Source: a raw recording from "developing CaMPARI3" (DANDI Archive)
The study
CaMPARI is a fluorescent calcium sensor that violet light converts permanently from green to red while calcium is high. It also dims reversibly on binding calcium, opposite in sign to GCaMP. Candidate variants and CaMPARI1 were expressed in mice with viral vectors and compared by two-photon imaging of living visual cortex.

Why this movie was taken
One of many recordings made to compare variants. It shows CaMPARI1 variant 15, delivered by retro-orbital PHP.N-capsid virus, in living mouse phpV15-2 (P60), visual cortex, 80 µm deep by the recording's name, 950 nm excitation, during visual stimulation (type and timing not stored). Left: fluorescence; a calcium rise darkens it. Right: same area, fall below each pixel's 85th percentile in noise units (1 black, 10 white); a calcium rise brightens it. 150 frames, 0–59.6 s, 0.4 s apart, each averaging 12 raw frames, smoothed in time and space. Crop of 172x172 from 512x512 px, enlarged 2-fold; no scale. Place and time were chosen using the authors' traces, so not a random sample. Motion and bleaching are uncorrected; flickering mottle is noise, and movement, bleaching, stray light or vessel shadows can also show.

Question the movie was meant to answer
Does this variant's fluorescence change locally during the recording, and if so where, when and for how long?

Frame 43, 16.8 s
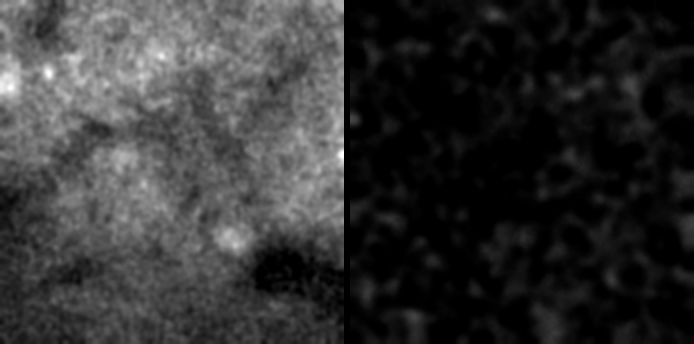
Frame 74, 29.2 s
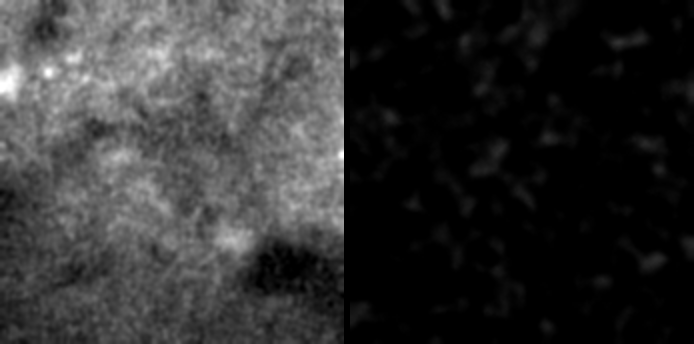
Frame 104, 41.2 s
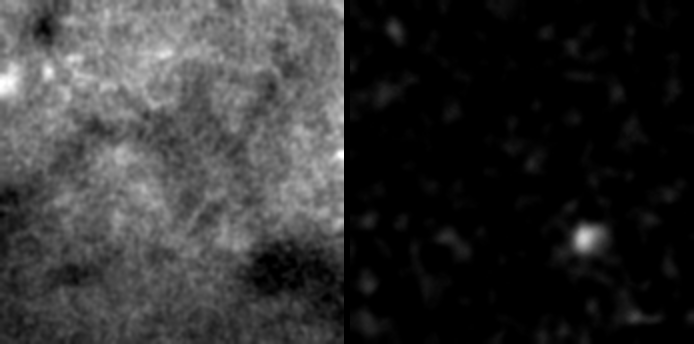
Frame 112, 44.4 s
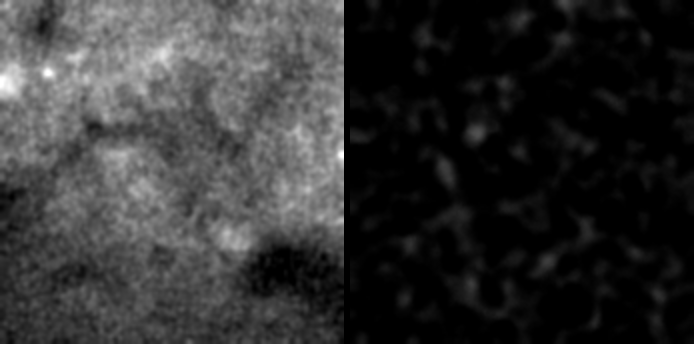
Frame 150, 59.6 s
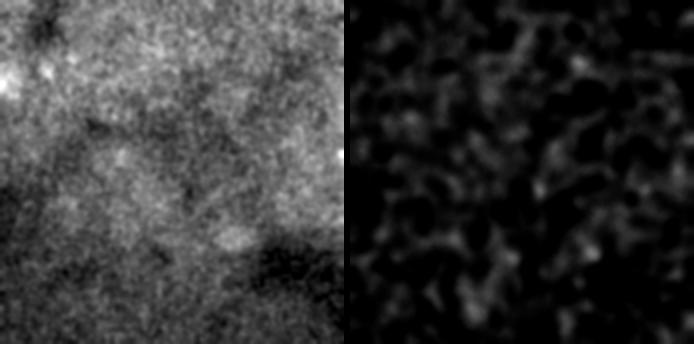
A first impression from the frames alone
One sensor-rich structure loses most of its brightness within about a second, ahead of the broad neuropil dimming, then recovers over several seconds. Seen: the structure is bright near 40 s, almost merges with its surroundings at 40.8-41.2 s while the rest of the fall map is nearly empty, and returns in the same place by about 47 s. Known: CaMPARI1 dims reversibly when calcium binds it. Inference: fast onset, slow recovery and a start before the broad 42.4 s dimming fit calcium entry into one cell or process. If the broad dimming is mainly vascular, an earlier focal fall is the order expected of a cell response preceding a blood response. Movement next to a vessel could look the same, and the strong isolated event happened once.

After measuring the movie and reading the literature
One bright cell-sized spot dims briefly
One bright, cell-sized spot beside a vessel in mouse visual cortex dims once for a few seconds and recovers, most likely because calcium rose in a single cell, although a small movement in depth has not been ruled out.

The test that would settle the cause, a calcium-insensitive label with depth scans, cannot be run on this clip, and one indirect check for movement in depth came out mildly unfavourable. The claim is therefore limited to one event in one cell-sized spot.

The spot sits at the edge of a dark vessel-like area. Between about 39 and 41 s it fades, and over six seconds it returns. It loses about 44% of its contrast, or a quarter of its light with the vessel core as zero, not most of its brightness. It is the deepest fall on the grid in raw amplitude, though not by per-pixel z.

Sideways movement is not the cause: shifts are a fraction of a pixel and five landmarks keep their contrast. The vessel, outlined at half level, does not change area as the spot fades; at a fixed level it appears to grow, but mostly a second later with the broad dimming. Against a purely in-place change, surrounding texture matches its average about 2 SD less well than usual, though inside the quiet range. The remaining light also shifts 1.5 px away from the vessel, and the dip lies off-centre toward it.

CaMPARI dims on binding calcium. Similar fades occur in one bright soma in 3 of 5 other movies, one of them far from any dark area. A calcium rise in one cell is the best account, at about 0.8; calcium, neuron and stimulus are all inferred. An 8 s field cycle and the recording length fit a published grating protocol, but the cycle is strong in 3 of 6 movies and dip phases agree in 3 of 5 cells.

The spot's half-fall precedes the field's by about a second here. In the three comparable cells elsewhere it led by 0.3 s or lagged by 0.4 and 1.0 s. The lead is a feature of this event, not a rule. The broad dimming may be blood absorption, known from GFP, or neuropil calcium; this clip cannot say which.

Averaging twelve frames and smoothing over 0.4 s blur the onset, so timing is good to roughly 0.4 s, but cannot make one spot fade for seconds. The excerpt was placed on the clearest dip, so that a dip is present says nothing about how often cells respond. The fall was measured in the fluorescence panel, so the right panel's baseline did not create it.

PMC9871923 already reports V1 neurons dimming by about a tenth during gratings with CaMPARI1. What remains new is the variant and delivery, in one event.

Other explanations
1. Small axial or vessel-linked movement. For: it touches a vessel; local texture match falls about 2 SD; remaining light shifts 1.5 px away from the vessel; the dip is off-centre toward it. Against: no lateral shift, landmarks hold, half-level vessel area does not change, texture values stay in the quiet range, and shift plus blur explains 13%. About 0.14. Uneven calcium change or the vessel's shadow could also make the dip off-centre.
2. Hemodynamic occlusion. For: gratings dim GFP (PMC12119086). Against: the surround falls less and later in this event. About 0.03. It remains possible for the broad 8 s dimming, which cannot be told from neuropil calcium here.
3. Noise or selection. For: the clip was chosen for its clearest dip, and the z-scan does not single it out. Against: deepest in absolute amplitude and sustained. About 0.03.
4. Calcium in a glial or mural cell: not excluded, contained in the main explanation.

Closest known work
Nearest: PMC9871923 (opened). CaMPARI1 and CaMPARI2 in mouse V1, 950 nm, 512x512 px, 30 frames/s; some neurons dim during gratings, median peak response about -0.105 for CaMPARI1. Same: sensor family, region, sign, size, probably protocol. Differs: intracranial AAV and CaMPARI1 itself, not variant 15 by systemic PHP.N. Left as new: only the same kind of dimming in this variant and delivery, in one event.
PMC6202339 (opened): CaMPARI2 and V1; CaMPARI1 releases calcium more slowly.
PMC10570384 (opened): 4 s grating plus 4 s gray used with jGCaMP7s.
PMC12119086 (opened): gratings dim GFP in two-photon imaging; bears on the broad dimming.

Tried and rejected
As causes: lateral drift, blur, duplicated frames, saturation, change in half-level vessel area. As claims: a common stimulus phase for all dips (half-falls at 3.2-3.7 s in three movies, 6.5 and 1.9 s in two), and a general lead of cell over field (1 of 4 events). The z-scan did not isolate the event. The first script failed on an import. Dropped from the first draft: 'two of them well clear of a large vessel'; one is.

